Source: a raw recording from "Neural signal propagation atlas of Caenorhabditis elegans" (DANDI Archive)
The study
The authors activate single head neurons of immobilized, awake C. elegans with a cell-sized two-photon spot, usually about every 30 s, while imaging calcium across the head, to measure how activity passes between neurons and compare this with the anatomical wiring.

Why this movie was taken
It is one clip of many, not chosen for what it shows, and may be uneventful. Worm 40 is a young adult of wild-type background (AML462), expressing nuclear GCaMP6s (brighter with more calcium) and the light-activated actuator GUR-3/PRDX-2 throughout its neurons. Small spots are neuronal nuclei; much larger blobs are probably not neurons. Left: fluorescence. Right: dF/F against the first 7 s, orange up, blue down, saturating at ±100%, each frame averaged with the one before. A ring marks the laser's aim from 3 s before a pulse and is red during it. Pulses: AQR, 7.7-8.2 s; OLQDL, 38.5-39.0 s. There are 119 frames at 2 per second (0-58.99 s), each a maximum projection of about 25 planes, so depth is lost. Motion and bleaching are uncorrected; movement gives paired orange and blue edges, and a flash only during a pulse may be laser artefact. Scale not recorded; the view may be rotated or mirrored.

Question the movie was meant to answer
Does calcium change in the targeted neuron or in others around each pulse, and if so where, when and in which direction?

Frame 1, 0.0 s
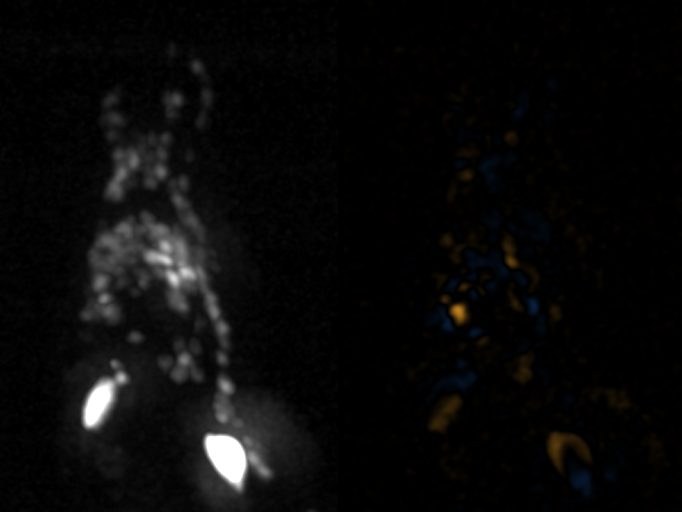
The head nervous system of an immobilized, awake worm is at rest before any stimulus. Neuronal nuclei cluster in ganglia around the pharynx, with the nose toward the sparse anterior files of nuclei. The nucleus-poor band between the anterior and middle clusters is probably where the nerve ring runs, the neuropil in which most head synapses form. The trailing chain of nuclei is probably ventral cord or retrovesicular neurons. The two saturated bodies are far too large to be neurons and may be coelomocytes carrying a marker.

These neurons signal largely through graded potentials, chemical synapses, gap junctions and neuropeptides, and calcium entering on depolarization brightens nuclear GCaMP6s. In other work, light-generated peroxide acts through PRDX-2 and GUR-3 to excite the cell. The pulses will test AQR, an oxygen-sensing neuron exposed to body fluid, then OLQDL, a nose-touch neuron, and whatever listens to them.

No ring is present, so any change now is spontaneous. Most nuclei sit near their own baseline. One spot at the rear of a lateral cluster is higher than its average over the first 7 s, possibly ongoing activity, but its dimmer flank, like the paired edges on the large bodies, suggests that slight movement contributes.

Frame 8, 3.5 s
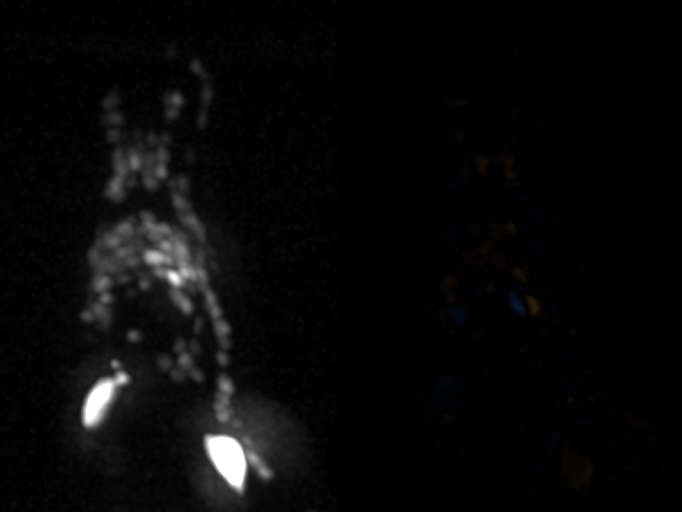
The network is still unstimulated, with no ring yet, and the head mostly settles toward a quiet baseline. The nucleus at the rear of the lateral cluster that began high does not fade by losing calcium. It is shifted inward in two of the first three frames and back in its usual place from 1.5 s on, without a clear change in its own brightness. Calcium bound to slow GCaMP6s cannot switch on and off within half a second, so this is movement of the tissue, and the apparent 2 s decline comes from averaging neighbouring frames.

On the other side, an elongated nucleus at the rear of the middle ganglia shows bright and dim edges that swap sides between 0.5 and 3.0 s, which marks the same kind of slight sideways shift rather than activity. The worm is awake, so residual muscle or pharyngeal activity may nudge the tissue, though drift would look the same. No group of neurons rises together, leaving a fairly stable background for the AQR pulse.

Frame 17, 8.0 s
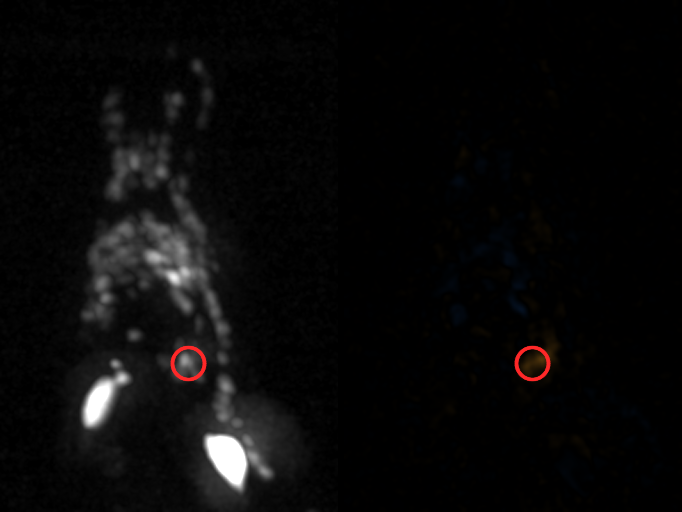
AQR is now being hit by the laser, but the glow at 8.0 s, midway through the pulse, is more likely laser-excited light than calcium. The target stays flat from 5.0 to 7.5 s, then its whole small rear cluster, beside the trailing chain, brightens about 1.6-fold within one frame. The dark tissue next to it, which holds no nucleus, brightens as well. If GUR-3/PRDX-2 is working as in other work, light-generated peroxide is beginning to act in AQR, but a calcium rise routed through a peroxide receptor should be confined to cells and need more time than this.

A real calcium rise should outlast the pulse and fade over seconds, while an artefact should vanish with it.

No distant neuron clearly responds yet. The slight dimming in the middle ganglia was already present at 6.0 s, lapsed and returned, so it is not inhibition by AQR. The elongated nucleus swaps its bright and dim edges again before the pulse, supporting the earlier reading of tissue movement.

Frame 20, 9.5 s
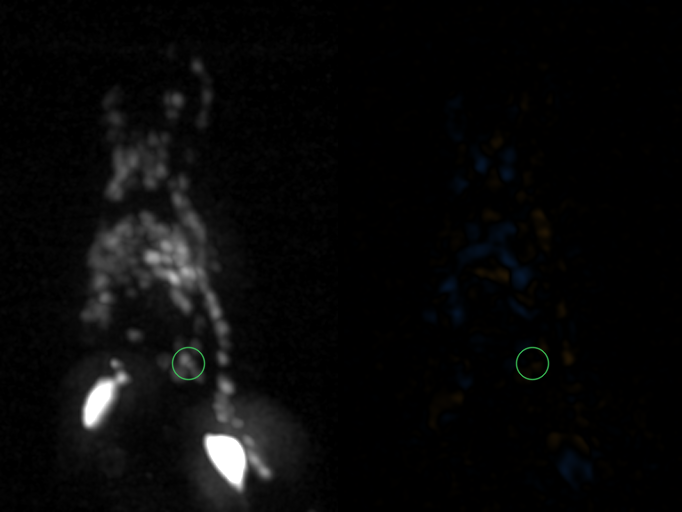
AQR shows no lasting calcium rise so far: its raw glow is confined to the 8.0 s frame and is back at baseline by 8.5 s, lingering in dF/F only because each dF/F frame includes the one before. GCaMP6s normally dims over seconds, so a loss this abrupt makes most of the earlier glow laser light rather than calcium. AQR may still have been weakly depolarized, or GUR-3/PRDX-2 may act more slowly than this, since light-generated peroxide must first engage the receptor.

In the wiring diagram AQR contacts command interneurons such as AVA and AVB, but no neuron here shows a clear driven response. By 9.5 s the anterior and middle ganglia carry patchy dimming interleaved with brighter slivers, while the large non-neuronal bodies gain paired edges, so a slight tissue shift, perhaps partly in depth, contributes. One of the brightest middle nuclei is about a fifth below its starting average, but it was already fading before the pulse, which argues against inhibition by AQR.

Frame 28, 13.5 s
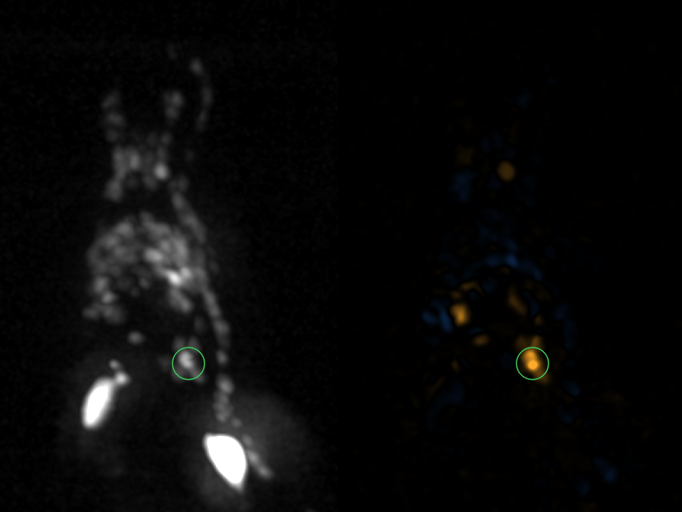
AQR is now responding: its calcium begins to build about 2 to 3 s after the pulse and is still climbing at 13.5 s. Its nucleus is barely above baseline at 10.0-11.0 s, distinct by 11.5 s, then brightens steeply. With the laser off, this cannot be its light, so the earlier doubt about a lasting response gives way to a delayed one. Peroxide signalling through PRDX-2 and GUR-3 probably depolarizes AQR slowly, with nuclear calcium and GCaMP6s adding lag, though spontaneous activity can't be excluded from one trial.

Nuclei just anterior to AQR also brighten, either as coupled neighbours or through spillover of its light. At 13.5 s a compact nucleus in the anterior ganglion lights up without a matching dim edge, making it the best candidate for a distant follower, by synapses or neuropeptides. The rear lateral nucleus brightens beside a dim flank, and the elongated nucleus shows paired edges at 13.0 s, so movement contributes there.

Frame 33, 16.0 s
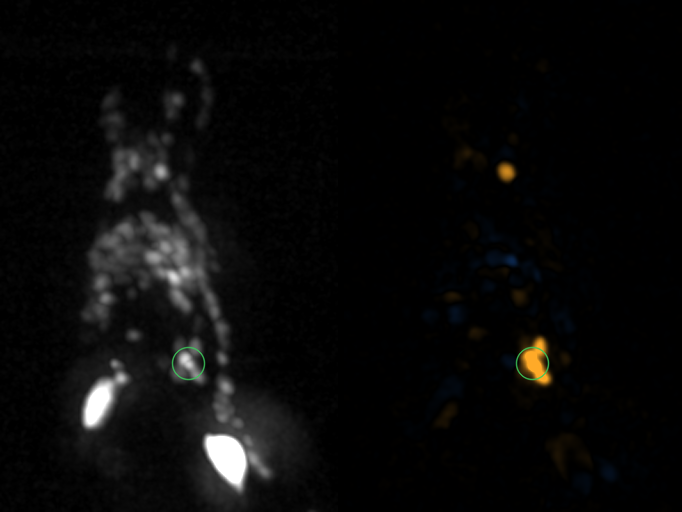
AQR's calcium stays high through 16.0 s, and the activity now involves several cells of its small rear cluster. AQR reaches the top of the dF/F scale by about 14.0 s, so any further climb is hidden. Nuclei just anterior and posterior to it strengthen from 14.5 s and become intense by 15.5-16.0 s. Their separate, later growth makes pure spillover of AQR's light less likely. AQR may recruit them through synapses or gap junctions, but they also carry GUR-3/PRDX-2, so the edge of the laser spot could have excited them directly.

The compact nucleus in the anterior ganglion also climbs steadily without a dim partner, strengthening its case as a real calcium riser. Its onset follows AQR's, but one trial cannot separate propagation from coincidence. By contrast, the rear lateral nucleus fluctuates with its dim flank and has lost its rise by 16.0 s, consistent with movement. The patchy middle-ganglion dimming remains weak and gives no convincing sign of inhibition.

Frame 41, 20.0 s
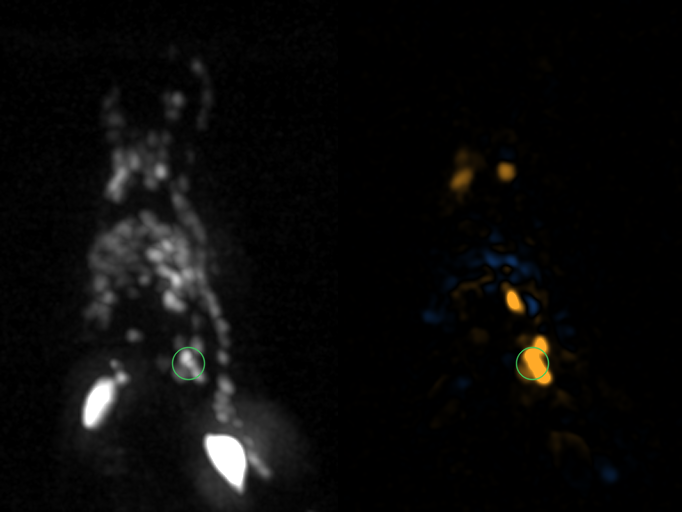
AQR and its rear-cluster neighbours hold their calcium high more than 10 s after the pulse, so the excitation is prolonged. In raw fluorescence AQR has levelled off at about 3.7 times baseline since 16 s, while the nuclei just anterior and posterior to it have kept climbing to about the same level. Persisting peroxide or sustained depolarization could maintain the plateau, and the later growth of the neighbours is what recruitment by AQR, or weaker direct excitation, would give.

The compact anterior nucleus has stopped climbing and stays near a plateau. Across the anterior ganglion, another group of nuclei brightens from about 17.5-18.0 s and remains raised without a dim partner, also visible in raw fluorescence. These neurons probably gain calcium and are new candidate followers, but a lag of about 10 s fits a slow peptide or multistep route, or spontaneous activity, as well as a direct synapse.

The elongated nucleus at the rear of the middle ganglia probably gains calcium too. Its fluorescence grows from about 16 s to over 1.5 times baseline, including in frames where it keeps its usual place and outline. At 20.0 s it also shifts and rounds up, with a dim lateral edge, while fine paired edges appear across nearby ganglia, so movement exaggerates the last step. Inhibition of its neighbours is not established.

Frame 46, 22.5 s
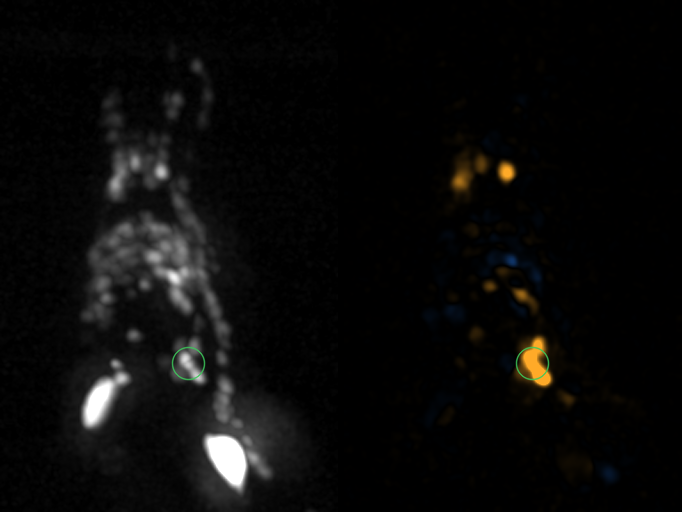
AQR's calcium is past its peak but falling only slightly about 14 s after the pulse: its raw fluorescence eases from about 3.7 to 3.5 times baseline. The posterior neighbour meanwhile reaches its highest level, about 4 times baseline. Pumps and buffers are therefore only just beginning to win over entry, and not yet in every cell.

The middle ganglia settle back toward their earlier position: the paired edges peak near 20.5 s and mostly fade by 21.5 s. The elongated nucleus regains its elongated outline, yet stays about 1.7 times as bright as at the start. The exaggerated signal at 20.0-20.5 s was therefore partly movement, but a real calcium rise lies beneath it, making this cell another candidate follower of AQR, by a slow route or by coincidence. The surrounding dimming weakens too, arguing against sustained inhibition by AQR.

The compact anterior nucleus dips during the movement, recovers by 21.5 s and is brighter at 22.5 s. Its persistence supports a real calcium rise, but the last step is a single frame. A nucleus between it and the opposite anterior group appears then too, so renewed spontaneous activity or a shift in depth could explain both.

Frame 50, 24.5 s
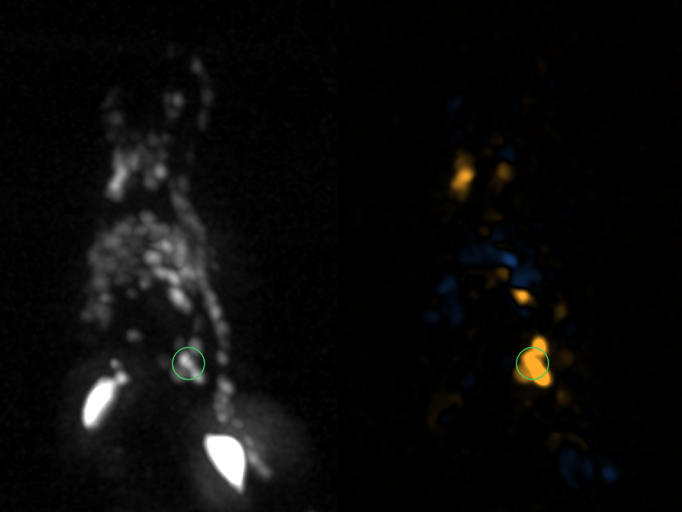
AQR and its rear-cluster neighbours keep calcium high about 16 s after the pulse. AQR itself is slightly dimmer in raw fluorescence, about 3.4 times baseline against 3.7 at its height, while the cluster as a whole is at its maximum, about 2.6 times. Clearance is probably starting to overtake entry in AQR before it does in its posterior neighbour.

The compact anterior nucleus loses most of its dF/F rise between 22.5 and 23.5 s, while the nucleus between it and the opposite group disappears. Nuclear GCaMP6s usually dims over several seconds, and the bright middle nuclei flicker up and down with these cells, so a fall this fast is mostly a small tissue or depth shift. Averaged over such flickers the compact nucleus still stands at 1.5 to 2 times baseline, so it remains a real riser and a candidate follower of AQR.

The elongated nucleus stays about 1.8 times its starting brightness, although a dim edge beside it shows that position adds to its shape. The opposite anterior group stays raised at about 1.5 times and becomes more concentrated, so it remains a candidate too. The middle-ganglion dimming spreads alongside brighter neighbours, which still does not establish inhibition.

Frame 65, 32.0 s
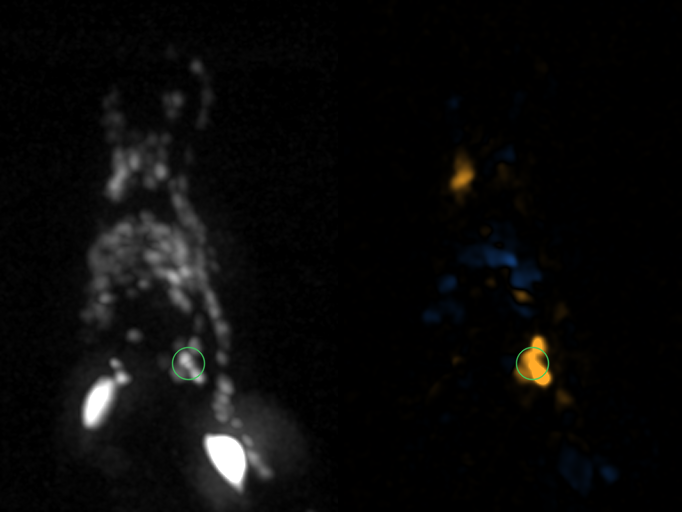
AQR and its rear-cluster neighbours keep calcium high about 24 s after the pulse, but the decline has begun: AQR is down to about 3.2 times baseline in raw fluorescence, though dF/F is still saturated. Peroxide signalling or sustained depolarization probably keeps supplying calcium, since GCaMP6s decay alone should have taken it much lower.

Brief shifts, at 26.0 and 31.0 s among others, make the elongated nucleus swell or the compact anterior nucleus and its in-between neighbour brighten, then all fall back. Averaged over these flickers, the compact nucleus declines slowly, from about 1.6 times baseline near 26 s to under 1.5 near 32 s, as expected of calcium being cleared. The elongated nucleus likewise eases from about 1.8 to 1.3-1.5 times. The opposite anterior group does not fade: it stays at about 1.5 times baseline throughout. All three remain possible followers of AQR, or spontaneously active cells.

The middle-ganglion dimming fluctuates with position, but beneath that one of the brightest nuclei has sunk steadily to about 60% of its starting brightness, in a decline that began before AQR's pulse. Falling spontaneous activity fits that better than inhibition by AQR.

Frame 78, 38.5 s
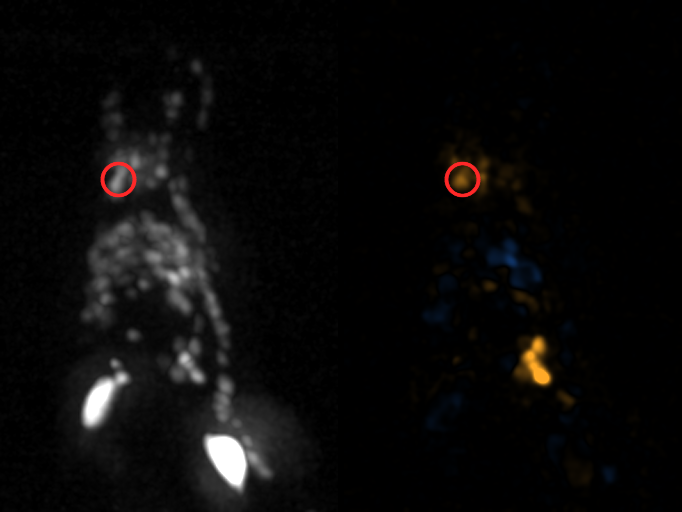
OLQDL is now being stimulated, but its neighbourhood was already active. The laser is aimed within the opposite anterior group that rose after the AQR pulse, so OLQDL or an overlapping neighbour enters with raised calcium. That group holds close to 1.5 times baseline from 32.0 to 38.0 s, fluctuating from frame to frame without a clear decline, as if entry still balances clearance. At 38.5 s the target has not brightened. A faint haze spreads over the anterior ganglion instead, resembling the stray laser light during AQR's pulse, so it does not yet show excitation or spread to partners. A real response would have to rise above this plateau after the pulse.

AQR's cluster is still strongly raised about 30 s after its pulse, but it is declining slowly and its glow narrows into separate nuclei, the posterior one strongest. Clearance now outpaces entry. The compact anterior nucleus returns to baseline by about 36 s, more than 20 s after its rise, apart from a brief brightening at 33.0 s that its in-between neighbour and the elongated nucleus share, again fitting a tissue shift. The middle-ganglion dimming predates the OLQDL pulse, so OLQDL did not cause it.

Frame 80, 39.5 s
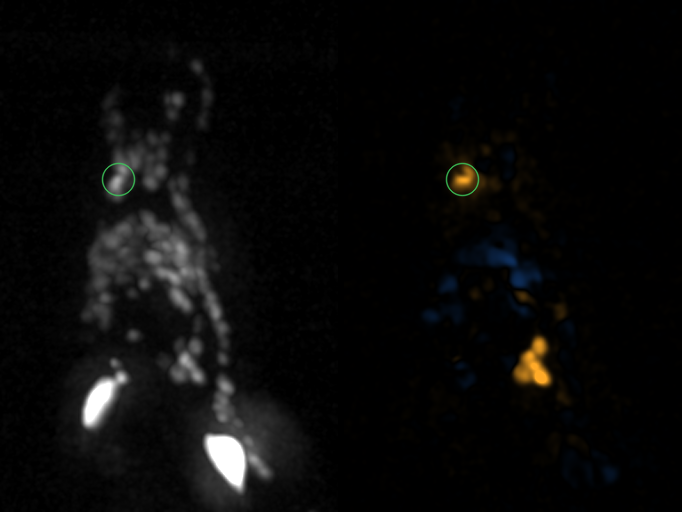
OLQDL shows no calcium response that can be separated from the laser flash. The dF/F signal at the target grows from 38.5 to 39.5 s and concentrates on a compact nucleus, but raw fluorescence of its group rises only during the pulse and is back at its earlier level, about 1.4 times baseline, in the first frame after the laser goes off. The dF/F frame at 39.5 s still includes the last pulse frame, so most of the remaining excess is laser-excited light. The nucleus at the centre stays as bright as it was before the pulse, which is the activity already present rather than a new rise. AQR too showed only a flash at this stage, so a delayed response could still come.

No follower is clear. In AQR's cluster, the nucleus on the inner flank brightens within 1 s, but its neighbours change shape and the middle-ganglion dimming rearranges too, so a tissue shift probably explains it better than transmission from OLQDL. The rest of that cluster remains strongly raised.

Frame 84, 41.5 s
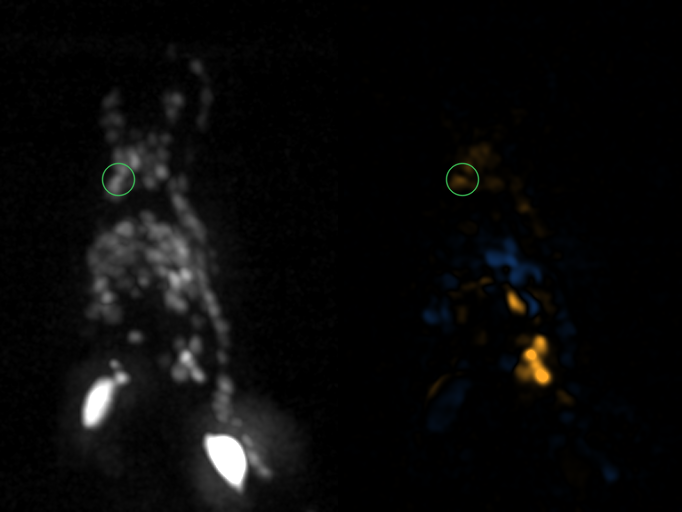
OLQDL's neighbourhood now loses calcium rather than gaining it. After the flash, raw fluorescence of the group sinks from about 1.45 times baseline before the pulse to 1.2-1.35 by 40.0-41.5 s, and dF/F at the target falls to a weak remainder. The earlier bout is probably ending, with calcium being cleared, and nothing here shows whether the pulse had any part in that timing. AQR needed 2 to 3 s to respond, so a delayed rise is still possible.

Several nuclei nearby in the anterior ganglion brighten faintly by 41.5 s, but they are weak follower candidates: the elongated nucleus regains its bright and dim edges from 40.5 s, and a large body shows them too, so the tissue is shifting. The middle-ganglion dimming persists without a clear step after OLQDL's pulse.

AQR's cluster stays strongly raised, at over twice its baseline. Its innermost nucleus fades briefly and recovers as the cluster changes shape, so that flicker is positional and says nothing about how fast calcium clears there.

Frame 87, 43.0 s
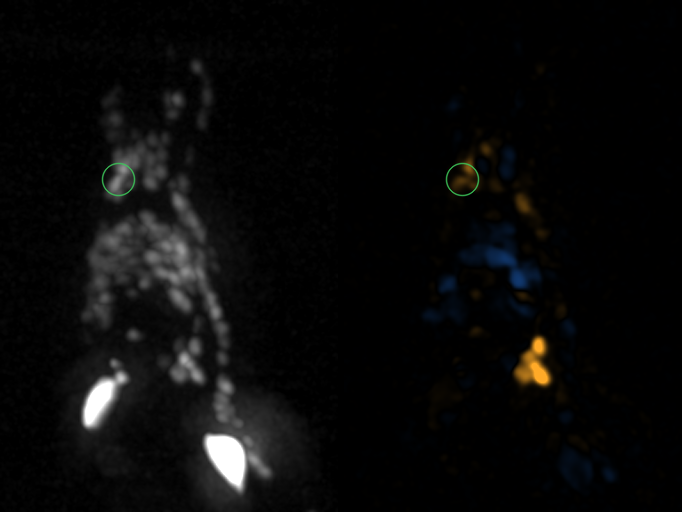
OLQDL's neighbourhood may be starting to gain calcium, about 4 s after the pulse. The centre of the target stays at its weak remainder, but the nucleus at its inner edge, which was near baseline throughout the earlier bout, lifts to almost 1.4 times baseline by 43.0 s, and the nucleus just above the target strengthens as well. AQR was already rising after this long, so this would be a slower or weaker response, and two or three frames cannot yet confirm it.

A nucleus at the front of the long lateral file, across the head from OLQDL, brightens over the same frames, reaching about 1.6 times baseline. It could be gaining calcium as a follower, but part of the anterior ganglion nearby turns dim from 42.5 s, so tissue movement may contribute.

That movement is clear farther back: the elongated nucleus loses most of its remaining signal by 42.5-43.0 s, and bright and dim edges in the lateral cluster peak at 42.0 s, then fade. A nucleus in AQR's cluster dims in the same step, probably through displacement, while its neighbours retain high calcium about 35 s after AQR's pulse. Middle-ganglion dimming persists but changes pattern, so inhibition remains unproven.

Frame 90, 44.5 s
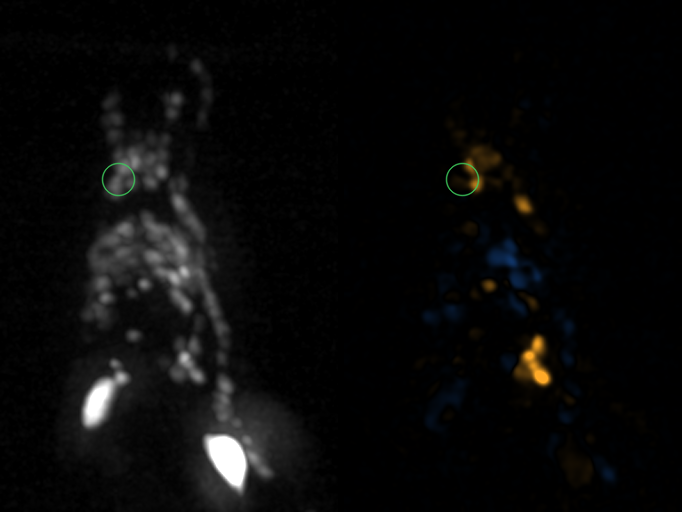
OLQDL's neighbourhood is gaining calcium 5 to 6 s after its pulse, though not at the centre of the aim. The nucleus at the target's inner edge doubles its baseline fluorescence by 44.0-44.5 s and the one just above stays near 1.9 times, while the central signal fades. The anterior ganglion keeps its place to well within a nucleus width, so these are separate cells brightening rather than the central nucleus displaced. Light-generated peroxide acting through PRDX-2 and GUR-3 could give this delay, but whether one of these nuclei is OLQDL cannot be told, and spontaneous activity remains possible.

The nucleus at the front of the long lateral file keeps rising without a dim partner, even after the nearby anterior-ganglion dimming disappears at 44.0 s. The movement explanation is therefore weaker, and this is now the best distant candidate follower. Its rise began within about half a second of the inner-edge nucleus, so the two could equally share an input.

The tissue is shifting again. Middle-ganglion nuclei sharpen and rearrange, one large body swings from bright to dim, and a compact inner nucleus appears within 1 s. That nucleus, the broader anterior glow and the reshaping of AQR's still-active cluster are probably partly changes in position. The middle-ganglion dimming shrinks with the shift, again giving no support for inhibition.

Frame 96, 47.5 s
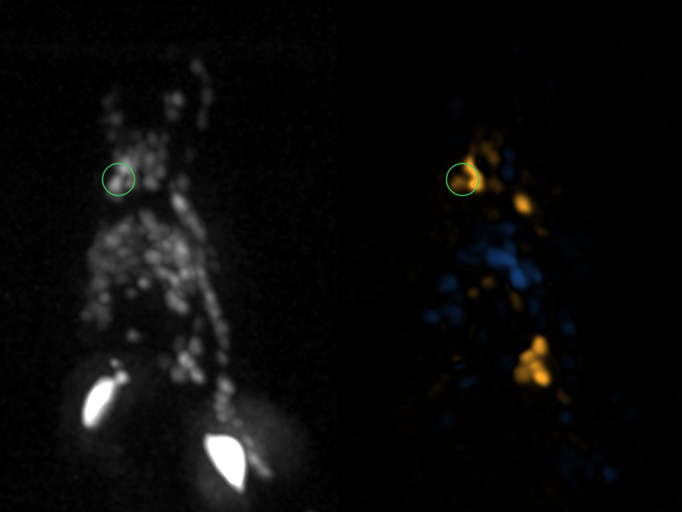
Calcium keeps rising around OLQDL's target, 6 to 9 s after the pulse. The nucleus at the target's inner edge climbs from just over 2 to about 3 times baseline, and by 47.0-47.5 s the centre brightens again too, in raw fluorescence as well. The tissue shifts at 45.0-45.5 s but then holds nearly still while the signal keeps growing, so movement alone explains it poorly. Slow peroxide signalling through PRDX-2 and GUR-3 could cause the delay. The inner-edge nucleus took little part in the bout before the pulse, so this is not simply that bout resuming, but a neighbour's response or spontaneous activity remains possible.

The nucleus at the front of the long lateral file stays raised, near twice baseline. It began to rise together with the inner-edge nucleus and before the centre recovered, so the order of events does not single out which cell leads. AQR's cluster remains strongly active but softens slightly after 46.0 s, consistent with slow clearance. Middle-ganglion dimming broadens with the shift and then persists, so inhibition remains unproven.

